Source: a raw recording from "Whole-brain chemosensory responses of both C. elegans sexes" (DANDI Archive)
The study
Adult hermaphrodites and males (NeuroPAL strain with GCaMP6s in all neuronal nuclei) are held in a U-shaped microfluidic trap with head and tail in one field. Food, pheromone, odour, salt, osmotic and toxic cues flow past the nose in random order, 15 s each, then 45 s of buffer, to compare responses across the brain between the sexes.

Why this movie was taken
It is one recording of many, not chosen for what it shows, and may be uneventful. One adult hermaphrodite (20220427_h2) gets isoamyl alcohol 1:1,000,000 from 15.4 to 30.1 s, its first presentation in the recording; buffer flows before and after. Left panel: whole field, head left (nose up), tail right, mid-body out of view; green is GCaMP6s (brighter means more calcium), magenta a calcium-insensitive red nuclear marker. Specks along the body can be gut autofluorescence. Right panel: head enlarged 2x, GCaMP6s alone in gray. Spinning-disk volumes, maximum projection of 23 planes, so depth is lost; 160 frames, about 0.38 s apart, 0 to 59.77 s; 0.4 µm pixels in the left panel. Contrast is fixed; motion and bleaching are uncorrected. No neuron is labelled by name.

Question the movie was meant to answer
Does calcium in head or tail neurons change around the weak odour delivery, and if so where and when?

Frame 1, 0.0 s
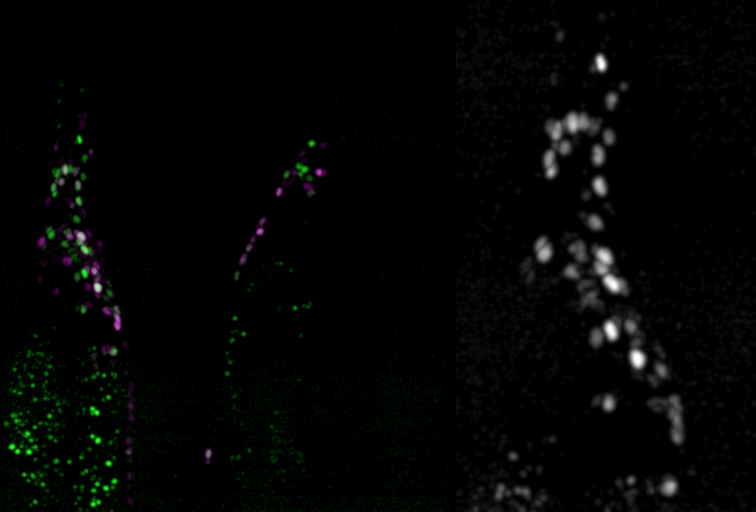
This is the nervous system of a living adult hermaphrodite, 302 neurons, held with its nose in flowing buffer. GCaMP6s sits in the neuronal nuclei, so we see cell bodies and slowly read nuclear calcium, not the wiring that joins them. In the head, a forward group of nuclei is probably the anterior ganglion. The sparser zone behind it likely includes the nerve ring, where neurites synapse, and the denser group further back would hold the lateral and ventral ganglia. The tail ganglia and a string of probable ventral cord motor neurons form the other group, while the many granules behind the head are mostly gut autofluorescence.

Odour enters through ciliated amphid endings at the nose. From other work, isoamyl alcohol lowers AWC calcium and its removal raises it, while AWA and AWB are excited at onset by a low dose of 0.01%, still about 100 times stronger than here [PMC8600271]. A response could therefore appear at either switch. Interneurons then weigh the signal for steering. At one part per million, the test is how far so weak a cue spreads.

The animal is now in buffer, 15 s before odour. Calcium signal is already uneven: a few posterior head nuclei and one near the nose are bright, others dim. Ongoing activity or differing GCaMP6s expression could explain this; only change over time will separate them.

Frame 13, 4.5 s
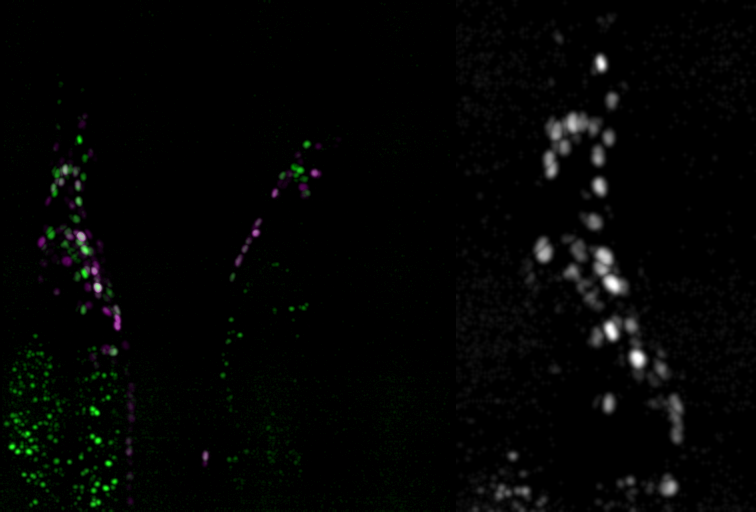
The head neurons hold a nearly steady calcium level in buffer. The brightest posterior head nuclei and the one near the nose stay bright throughout, and the forward group keeps its pattern. That argues against these cells being caught in brief transients at the start, but sustained tonic calcium and high GCaMP6s expression both still fit. A few faint nuclei in the posterior group look slightly dimmer or rearranged, which is too small to call a response and could come from slight tissue movement or early bleaching.

The clearest event is mechanical: late in the interval, the tail ganglia and nearby cord nuclei shift together toward the head side while the head stays put. Because the red marker moves along with GCaMP6s, this is the tail moving, probably through a small body-wall muscle contraction, and not a calcium change. No accompanying motor neuron calcium rise is evident. This quiet head is a useful baseline for the odour, still about 11 s away.

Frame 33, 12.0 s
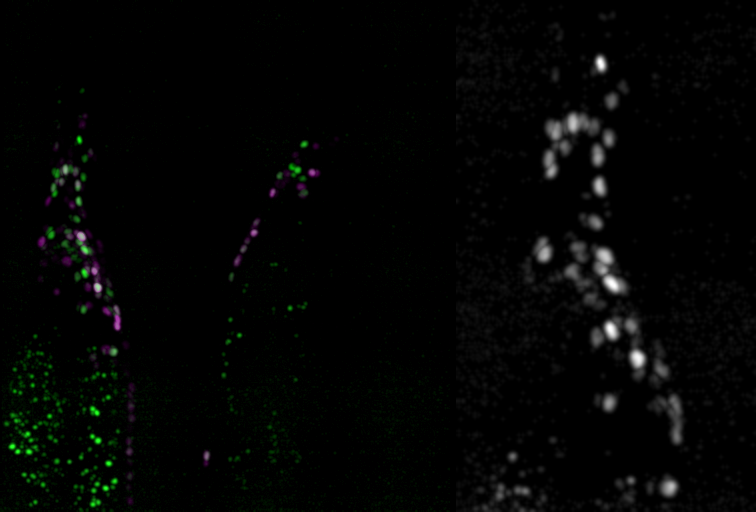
The head network keeps one steady pattern in buffer, and no neuron shows a clear calcium transient in this interval. The bright nucleus near the nose, the forward group and the brightest posterior head nuclei stay within a few percent of their starting level, with a slight fade that the red marker shares and that is probably bleaching. The faint nuclei among the posterior ganglia waver mostly from one time point to the next.

Twelve seconds without a burst makes high GCaMP6s expression or sustained tonic calcium more likely for the brightest cells, but cannot separate those two. Slow nuclear GCaMP6s could also smooth over fast, small events.

The tail completes a single quick pull. The tail ganglia reach a peak of about 3.6 µm toward the head side at 6 s, roughly 3 s after the movement began, then ease back by about 1 µm by 10 s and nearly stop. The red marker and the neighbouring gut granules move with them, so a whole stretch of body has shifted. A fast pull with partial recoil fits a brief posterior muscle shortening better than passive settling, although no muscle signal is recorded. Tail neurons show no convincing calcium rise with it. Odour arrives in about 3 s, so this pattern is the pre-stimulus reference.

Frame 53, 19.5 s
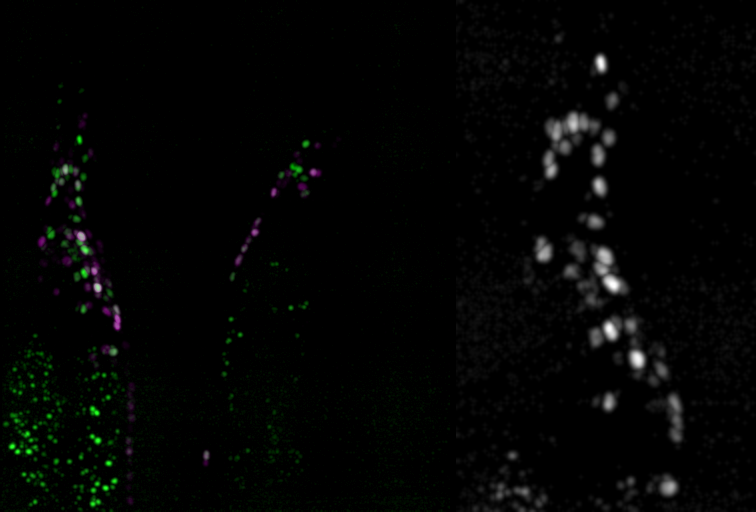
The odour reaches the nose at 15.4 s, yet the nervous system shows no clear calcium response in the next 4 s. No head nucleus steps up or down at the switch beyond its usual variation. The nucleus near the nose and most of the forward group stay within about 5% of their buffer level. Some of the brightest posterior head nuclei lose roughly 5 to 10%, but this is a smooth slope that began before the odour, and the red marker is fading as well, so it cannot be assigned to the cue.

This does not mean the odour goes undetected. Known AWC behaviour predicts a fall in calcium during odour, which would be hard to see if the cell were already dim. AWA or AWB could be excited at onset, but too weakly to rise above the flicker of faint nuclei. What the movie does argue against is a strong, widespread activation at onset.

The tail ganglia ease about 0.5 µm away from the head side, red marker included, continuing the recoil from the early pull, with no evident calcium change. Odour removal at 30.1 s remains the important test.

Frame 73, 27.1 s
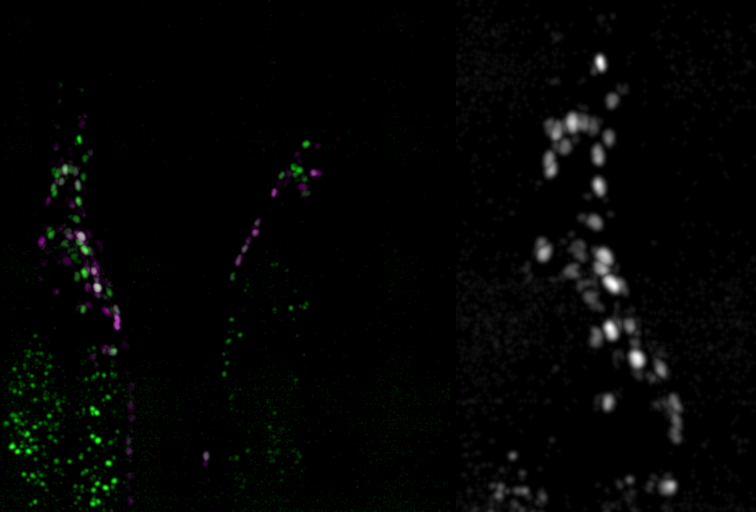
The nervous system stays in the same pattern through nearly 12 s of odour, and no head or tail neuron shows a clear calcium rise or an abrupt fall. The nucleus near the nose, the forward group and the bright posterior head nuclei all fade slowly, by a few percent in most and about 10% or slightly more in some of the brightest posterior ones since before the odour. The red marker fades over the same time, which fits bleaching; a small additional calcium decline in those posterior cells cannot be excluded.

The longer wait weakens one explanation offered earlier: nuclear GCaMP6s lags by seconds at most, so delay alone is unlikely to hide a strong, sustained activation. In a male of the same study given a much stronger dose, several head nuclei brightened two- to nearly fourfold during the odour, so this preparation can report such a response. A small drop in an already dim AWC could still go unseen.

In other whole-brain recordings, immobilised worms often alternate between coordinated forward and reverse command states [PMC6158224]. No such switch is visible here, and the tail now holds still, so the motor circuit is probably staying in one state. Odour removal is 3 s away.

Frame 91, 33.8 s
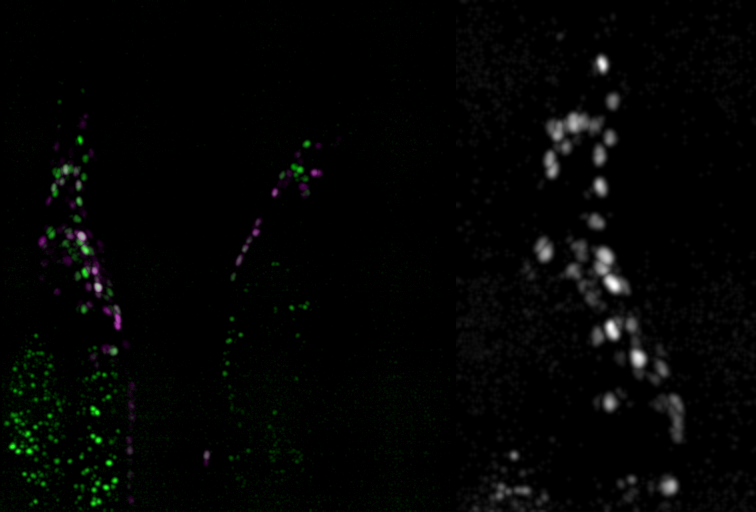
Odour leaves the nose at 30.1 s, but the nervous system shows no clear off-response in the next 3.7 s. AWC cell bodies should lie among the posterior head ganglia, and in other work the inward current that follows isoamyl alcohol removal begins after about 1.3 s [PMC8600271]. Here no faint nucleus in that group brightens and stays bright, and the bright nuclei continue their slow fade without a step.

One nucleus in the forward group brightens by about a quarter for roughly 1 s near 33 s. This is unlikely to be calcium: the red marker there rises over the same seconds, and the head shifts by about 0.25 µm at that moment, which would carry the nucleus into better focus. So brief a rise and fall would also be unusual for nuclear GCaMP6s.

This weakens the case for a strong AWC off-response that then recruits many interneurons. The cue may be too dilute, or a small rise may be hidden by overlapping nuclei. The circuit's state also matters: in paralysed worms the reversal interneuron AVA usually rises at isoamyl alcohol removal if it was low, but not if it was already high [PMC6158224]. Fluid exchange at the nose could lag the valve, so a late rise remains possible.

Tail neurons keep their signal and move only by that same quarter of a micrometre, giving no sign of a change in motor state.

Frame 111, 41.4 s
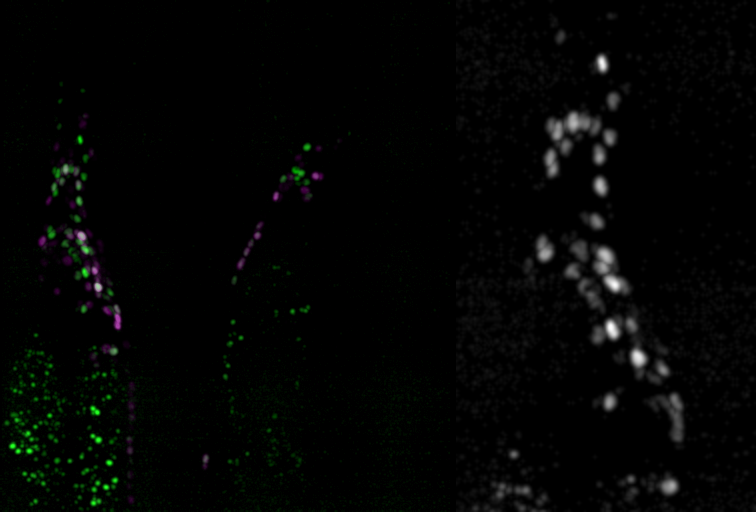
The head neurons keep the same pattern to 11 s after odour removal, with no delayed off-response. The bright posterior nuclei, the one near the nose and the forward group only continue their slow, shared fade. Faint nuclei among the posterior ganglia, where AWC should lie, change shape and brightness only within their usual flicker. Slow fluid exchange at the nose is now a poorer explanation for the missing response. A cue too weak to engage this animal's network, a command state that was unreceptive, or a small AWC signal lost among overlapping or dim nuclei fits better.

The only clear event is mechanical. After holding nearly still, the tail ganglia and nearby cord nuclei begin to slip at about 39.8 s and have moved roughly 1.4 µm by 41.4 s, mostly toward the mid-body, with the red marker and the neighbouring gut moving along. Posterior body-wall muscles probably shortened slightly. This is the second such pull, about 36 s after the first. One guess is a weak posterior contraction of the defecation rhythm, which in feeding worms recurs about every 45 s and is triggered by protons released from the gut, not by motor neurons [PMC9120479]. One interval cannot establish a rhythm, and a slip in the trap is possible. No head neuron changes with it, and tail calcium shows no convincing rise, so nothing links the movement to the odour.

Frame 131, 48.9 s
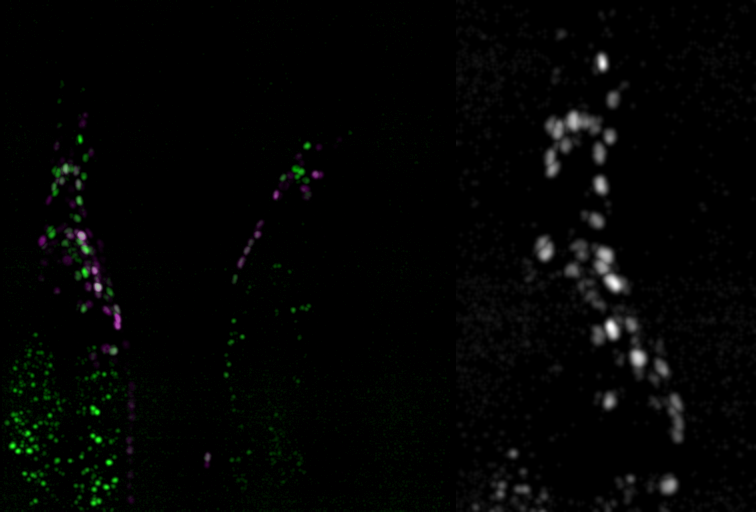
The nervous system keeps its pattern to nearly 19 s after odour removal, and no head or tail neuron shows a clear calcium transient. The forward group, the nucleus near the nose and the bright posterior head nuclei go on fading slowly together with the red marker, as bleaching would do. A few faint nuclei among the posterior ganglia end marginally dimmer, but they waver as much between neighbouring time points. A late off-response is now unlikely, since fluid exchange and nuclear GCaMP6s should not add this much delay.

The tail ganglia and cord nuclei finish their pull and then partly relax. They slide about 0.3 µm further toward the mid-body until 42.5 s, stay there for about a second, and return by about 0.8 µm between 43.6 and 47 s, with the red marker moving along. A pull of under 3 s, a short hold and a return of similar length fit a small muscle contraction that relaxes; elastic recoil of the body against the trap would also bring the tail back. In the defecation rhythm, the enteric motor neurons AVL and DVB fire about 3 s after the gut calcium wave [PMC9120479]. No tail nucleus brightens convincingly here, which lends that explanation no support but does not exclude a contraction without expulsion.

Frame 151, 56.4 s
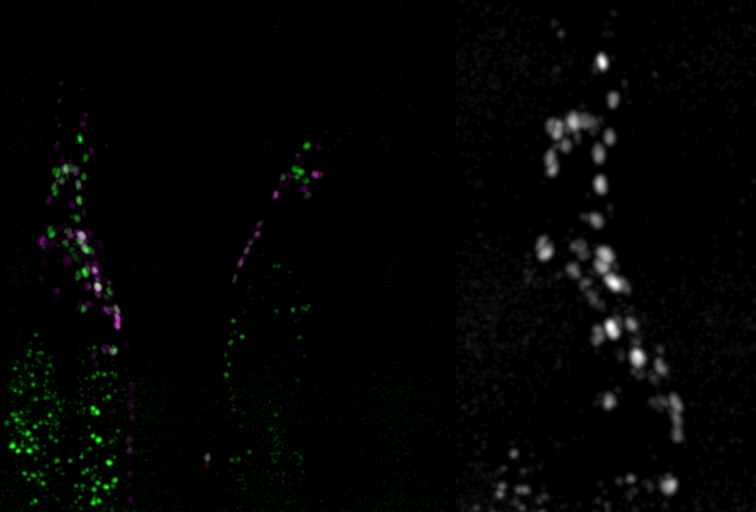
The nervous system remains in the same pattern to 26 s after odour removal, and no head or tail neuron shows a calcium transient. The nucleus near the nose, the forward group and the bright posterior head nuclei keep their order of brightness while fading slowly. Over the posterior head as a whole, GCaMP6s is down by about 16% and the red marker by about 12% since just before the odour, so most of the loss is probably bleaching. Several cord nuclei near the tail have dimmed more, again in both signals, which points away from calcium. Faint posterior nuclei again waver from moment to moment, with no step. The tail ganglia and cord nuclei now hold still, so the small posture change has settled.

With about 3 s left, the movie shows no obvious calcium response at odour onset, during it or after removal. That argues against broad recruitment of the network by this dilution in this one trial, but not against detection: a small, graded AWC change could stay within the sensory layer, or be hidden among overlapping nuclei. Testing that would need motion- and bleach-corrected traces from identified neurons over repeated presentations.

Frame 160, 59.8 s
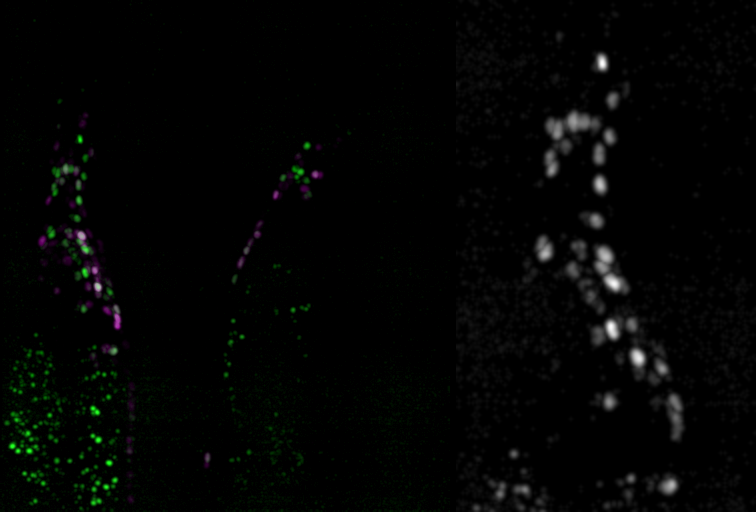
The nervous system ends the minute in the pattern it began with, with no head or tail neuron showing a calcium transient nearly 30 s after odour removal. The nucleus near the nose is about a tenth dimmer than just before the odour. The bright posterior head nuclei have lost between about a tenth and a quarter, gradually and without a step at either switch. The red marker has also faded, so bleaching accounts for most of this. Two of the brightest posterior nuclei lost clearly more than their own red marker, which could mean faster GCaMP6s bleaching or a slow fall in calcium that began before the odour. The tail ganglia and cord nuclei stay in place, so the body is also still.

A steady pattern is not necessarily a quiet brain, because neurons held at constant high calcium would look the same.

For the question asked, the only clear events were small tail movements, none tied to the odour by a visible calcium change. This first exposure probably left the wider network undisturbed, either because the cue was too weak for this animal, because its command state was unreceptive, or because any sensory signal stayed small and local. One unreplicated trial cannot separate those.

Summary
In *C. elegans*, amphid sensory neurons sample odour at the nose and pass signals through nerve-ring interneurons to motor neurons. Nuclear GCaMP6s reports slow calcium changes in their cell bodies. In other work isoamyl alcohol lowers AWC calcium and its removal raises it, while AWA and AWB are excited at onset by a low dose still far above this one [PMC8600271].

Here the head neurons kept one uneven pattern for the whole minute: in buffer (0 to 15.4 s), in odour (15.4 to 30.1 s) and in buffer again. Bright nuclei faded gradually, by about a tenth to a quarter, and faint posterior nuclei wavered. The red marker faded too, so most of this is probably bleaching. A brief brightening of one forward nucleus near 33 s came with a small tissue shift and a rise in its red marker, so it was probably movement.

The tail made two quick pulls. From about 3.2 s it moved 3.6 µm, peaking at 6 s, then eased back. From 39.8 s it slipped about 1.6 µm toward the mid-body, peaking at 42.5 s, returned about 0.8 µm by 47 s and settled. The red marker and gut moved along, without a convincing calcium change in tail neurons.

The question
No clear calcium change around the odour is visible in head or tail neurons. Steps in head signal at onset and at removal are no larger than at other times. In a male given a far stronger dose, several head nuclei rose two- to nearly fourfold, so a response of that kind would have shown.

The movie answers the question partly. It argues against broad, strong recruitment in this trial; a lasting change of about 10% in a bright nucleus should also have shown. It cannot exclude a small AWC response, because cells are unnamed and overlap in projection, faint nuclei flicker, and bleaching is uncorrected. Nor can one trial separate an undetected cue from a local sensory response. Another hermaphrodite given the same dilution had one posterior head nucleus that about doubled during the odour, so the dose may not be too weak for every animal, although one such case could be spontaneous.

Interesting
1. The head network shows no spontaneous switch in 60 s. Two other hermaphrodites given this dilution showed large, coordinated changes in several head nuclei, whereas one given only buffer was as steady as this one. This could be one long-lasting command state or quiescence. State matters: in paralysed worms AVA rises at isoamyl alcohol removal only if it was low beforehand [PMC6158224]. The absence of a switch is fairly sure; the cause is a guess. Longer recordings with identified AVA, RIB and RIS would test it.

2. The tail pulls twice, about 36 s apart, while the head stays nearly still. Local muscle shortening fits the speed and partial relaxation. It might be a weak posterior contraction of the defecation rhythm, which recurs about every 45 s and is driven by protons from the gut [PMC9120479]; slippage in the trap is the alternative. The movement is certain, its origin open. Gut and muscle calcium imaging over many cycles would test it.

3. Neurons differ in GCaMP6s relative to the red marker: several cord nuclei are mostly red, while some tail nuclei show almost only GCaMP6s. Low motor neuron calcium would fit little movement, but unequal expression of either protein is equally likely, and the two signals are scaled separately for display. Confidence in the difference is moderate, since overlap in projection may mix cells. Per-neuron ratios, calibrated by saturating calcium or a calcium-insensitive GFP under the same promoter, would test it.

